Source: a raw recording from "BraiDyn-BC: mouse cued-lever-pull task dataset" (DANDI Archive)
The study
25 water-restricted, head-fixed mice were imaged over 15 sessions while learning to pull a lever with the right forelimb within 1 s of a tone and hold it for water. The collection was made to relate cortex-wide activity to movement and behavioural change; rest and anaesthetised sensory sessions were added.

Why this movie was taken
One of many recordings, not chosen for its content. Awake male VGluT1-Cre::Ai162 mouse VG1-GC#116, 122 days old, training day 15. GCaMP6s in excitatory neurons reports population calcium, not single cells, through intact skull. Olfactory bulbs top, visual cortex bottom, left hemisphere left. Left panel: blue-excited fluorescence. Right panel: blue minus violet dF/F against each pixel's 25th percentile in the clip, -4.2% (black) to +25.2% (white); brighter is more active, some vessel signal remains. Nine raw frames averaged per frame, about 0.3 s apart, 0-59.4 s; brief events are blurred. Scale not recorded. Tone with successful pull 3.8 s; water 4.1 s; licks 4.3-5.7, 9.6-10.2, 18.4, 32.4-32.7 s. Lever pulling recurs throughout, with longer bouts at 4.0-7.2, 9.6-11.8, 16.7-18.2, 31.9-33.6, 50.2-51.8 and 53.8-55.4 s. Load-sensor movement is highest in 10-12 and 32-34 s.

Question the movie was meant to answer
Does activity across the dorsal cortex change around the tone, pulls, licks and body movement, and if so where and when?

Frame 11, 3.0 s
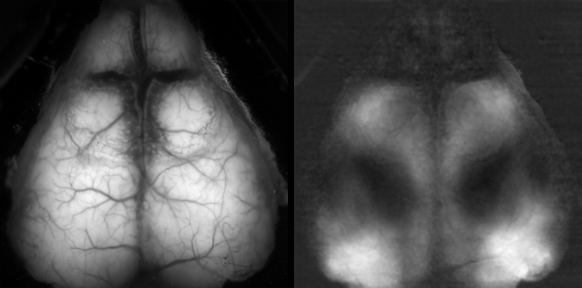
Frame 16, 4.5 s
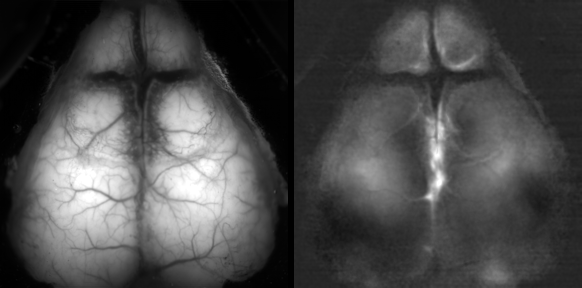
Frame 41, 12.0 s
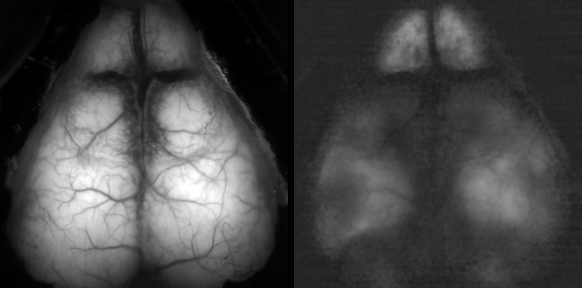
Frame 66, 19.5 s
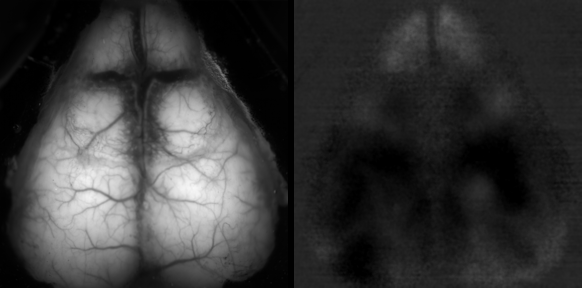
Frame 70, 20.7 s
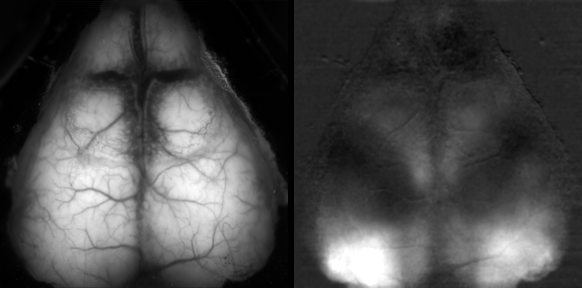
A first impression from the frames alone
Every strong visual burst comes 0.3-1.5 s before an uncued or cued pull. Seen in frames plus lever times: nine of nine strong bursts (3.0, 20.7, 22.8, 25.5, 27.9, 41.1, 42.3, 46.5, 48.9 s) precede a pull, against about 44% expected for one randomly placed burst. Limb-trunk cortex rises only with the pull. A visual area leading a forelimb action with no listed stimulus is not predicted by the task. Inference: it could mark arousal, an orienting or eye movement, self-initiated preparation, or unrecorded visual input. Bursts are clustered and not independent, and several pulls had no burst, so it is not obligatory.

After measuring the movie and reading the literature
Visual cortex bursts fall in pauses between pulls
In a mouse working in the dark, all nine strong visual cortex bursts in one minute came in pauses between lever pulls and just before the next pull, but pulls came so often that a pause of the same age without a burst would end about as soon, and two of three other mice had bursts without any closer link to pulls while the third gave too few to judge.

What could not be tested comes first. These movies carry no eye, pupil or face video, one minute each and 0.3 s frames, so the cause of the bursts is unknown. The timing test that could be run came out against a lead in this clip.

The bursts are real. Nine of nine abrupt rises of visual cortex reach 11-24% dF/F on both sides and are present in raw blue fluorescence. Retrosplenial and medial frontal strips join; limb-trunk cortex stays flat until the pull; lateral frontal cortex joins only some. All nine peak 0.3-1.5 s before the next listed pull, as the first reader wrote.

Does a burst bring the pull closer? Pauses last only 1.0-3.2 s, and 63% of random non-pull moments already lie within 1.5 s of a pull, not 44%. Placing bursts at random in their own pause still favours a lead (p=0.02-0.04). But bursts tend not to come right after a pull, and later moments are closer to the next pull anyway. Comparing each burst with pauses of the same age removes the effect: 7.6 of 9 expected within 1.5 s, p=0.18; mean lead 0.78 vs 0.89 s, p=0.16-0.26. Pauses with a burst are not shorter than those without (2.39 vs 2.01 s). 10 of 18 testable pulls had no burst.

Other recordings split by mouse. Other2 gives 4 of 8 against 4.0 expected, other3 0 of 2, the resting mouse 0 of 9 with whole-cortex events that may differ in kind. The same mouse on day 2 gives 3 of 3 with leads shorter than matched pauses (p=0.01-0.04, n=3). Its two sessions together are 12 of 12, about p=0.04 uncorrected. That result goes against my reading and keeps a link in this one mouse open. In the other movies 4 of 17 bursts fall within pulls, so bursts are not confined to pauses in general.

The picture shifts 0.08-0.20 px at bursts. Simulated registration of a brighter posterior cortex predicts this (r=0.88), though not when high-pass filtered, so it is probably processing rather than head movement.

Recording was in darkness with shielded excitation. The paper's text gives pull-aligned averages and no such bursts; its figures were unavailable. Nearest is Mitelut and colleagues, where visual cortex predicts self-initiated pulls latest. Spontaneous V1-retrosplenial co-activity and V1 rhythms in waking immobility are known.

Inference: spontaneous bursts placed in pauses, with an apparent lead coming mostly from the lever rhythm.

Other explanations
1. A real lead in this mouse, as preparation or an eye or arousal step before a self-paced pull (about 20%). For: 12 of 12 bursts in pauses over two sessions, day 2 mean lead p=0.01-0.04. Against: main movie time-matched p=0.16-0.26; pauses with bursts not shorter; 10 of 18 testable pulls have none; absent in three other mice (one with only 2 bursts).
2. Saccade, blink or arousal as the source of the bursts (about 45% as source; compatible with either timing account; untested). For: abrupt, bilateral, V1-dominated; saccades drive V1 with the retina blocked. Against: nine bursts in a minute exceeds the 3.1 saccades per minute reported there.
3. Light input (5%). Task and imaging in darkness, excitation shield, infrared lamps; left-panel background flat (coarse 8-bit). Excitation leaking into a moving eye not excluded.
4. Movement artefact (3%). Every burst carries a 0.08-0.20 px whole-picture shift in eight or nine of nine cases. Multiplying the mean image by the dF/F map and re-registering predicts it (r=0.88), so it is probably a by-product of rigid registration. Against that: with a high-pass filter the simulation gives no such shift, and the paper does not state the filtering used.
5. Epileptiform events of GCaMP6 lines (7%). Large, brief and bilateral, but those are strongest antero-laterally and usually small or rare in visual cortex; the source authors report none. Width is not measurable at 0.3 s.
6. Projection, averaging or excerpting. Nine-frame averaging and the 25th-percentile baseline cannot make bursts seen in raw blue. Averaging blurs the lead by up to 0.3 s: the 42.3 s frame ends at 42.6 s, when the pull starts, though slow GCaMP6s puts the true onset earlier. The one-minute excerpt limits N and could have caught an unusual stretch.

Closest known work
Nearest: PMC9671502 (opened, passages). Same: widefield GCaMP in mice making self-initiated lever pulls, with upcoming pulls decodable seconds ahead. Differs: limb somatosensory cortex generally most informative, visual cortex informative latest, and no discrete visual bursts in the passages read.
PMC12894671 (opened, passages): spontaneous 5-Hz bouts in V1 with co-occurring retrosplenial activity in awake mice. Same: spontaneous V1-retrosplenial co-activation. Differs: voltage imaging, a rhythm not resolvable here, no lever.
PMC6367010 (opened, passages): frequent 3-6 Hz epochs in V1 in waking immobility; LFP, no lever.
PMC9534749 (opened, passages): saccades activate V1 without retinal input; electrophysiology, no pull.
PMC5604087 (opened, passages): epileptiform events, different map.
PMC5328594 (opened, passages): spontaneous cortex-wide motifs in awake and anaesthetised mice.
PMC9653484 (abstract only): occipital and retrosplenial activation in REM sleep.
Left as new: only the placing of such bursts in pauses of a lever task in darkness, in one mouse clearly.

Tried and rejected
Fixed 0.9 s post-pull silence as the main argument: demoted, because it was post hoc and other movies have bursts 0.2 s after a pull; replaced by the time-since-pull match. Pull-triggered visual average: main movie exceeds the pointwise 97.5% shift limit (0.39 SD) at -0.6 s (0.43) and -0.3 s (0.66), which favours the first reader; the other four awake movies stay within the limit at all pre-pull lags. Image shift as a movement proxy: rejected, since simulated registration bias correlates with it at r=0.79-0.93 in five awake movies, but only without high-pass filtering. First run of that simulation crashed. Pooled tests at rise thresholds 6-12% without the main movie: p=0.29-0.54, never above chance; with it p=0.04-0.11. Load sensor comes as 2 s means, too coarse. Burst width and rise are limited by 0.3 s frames.

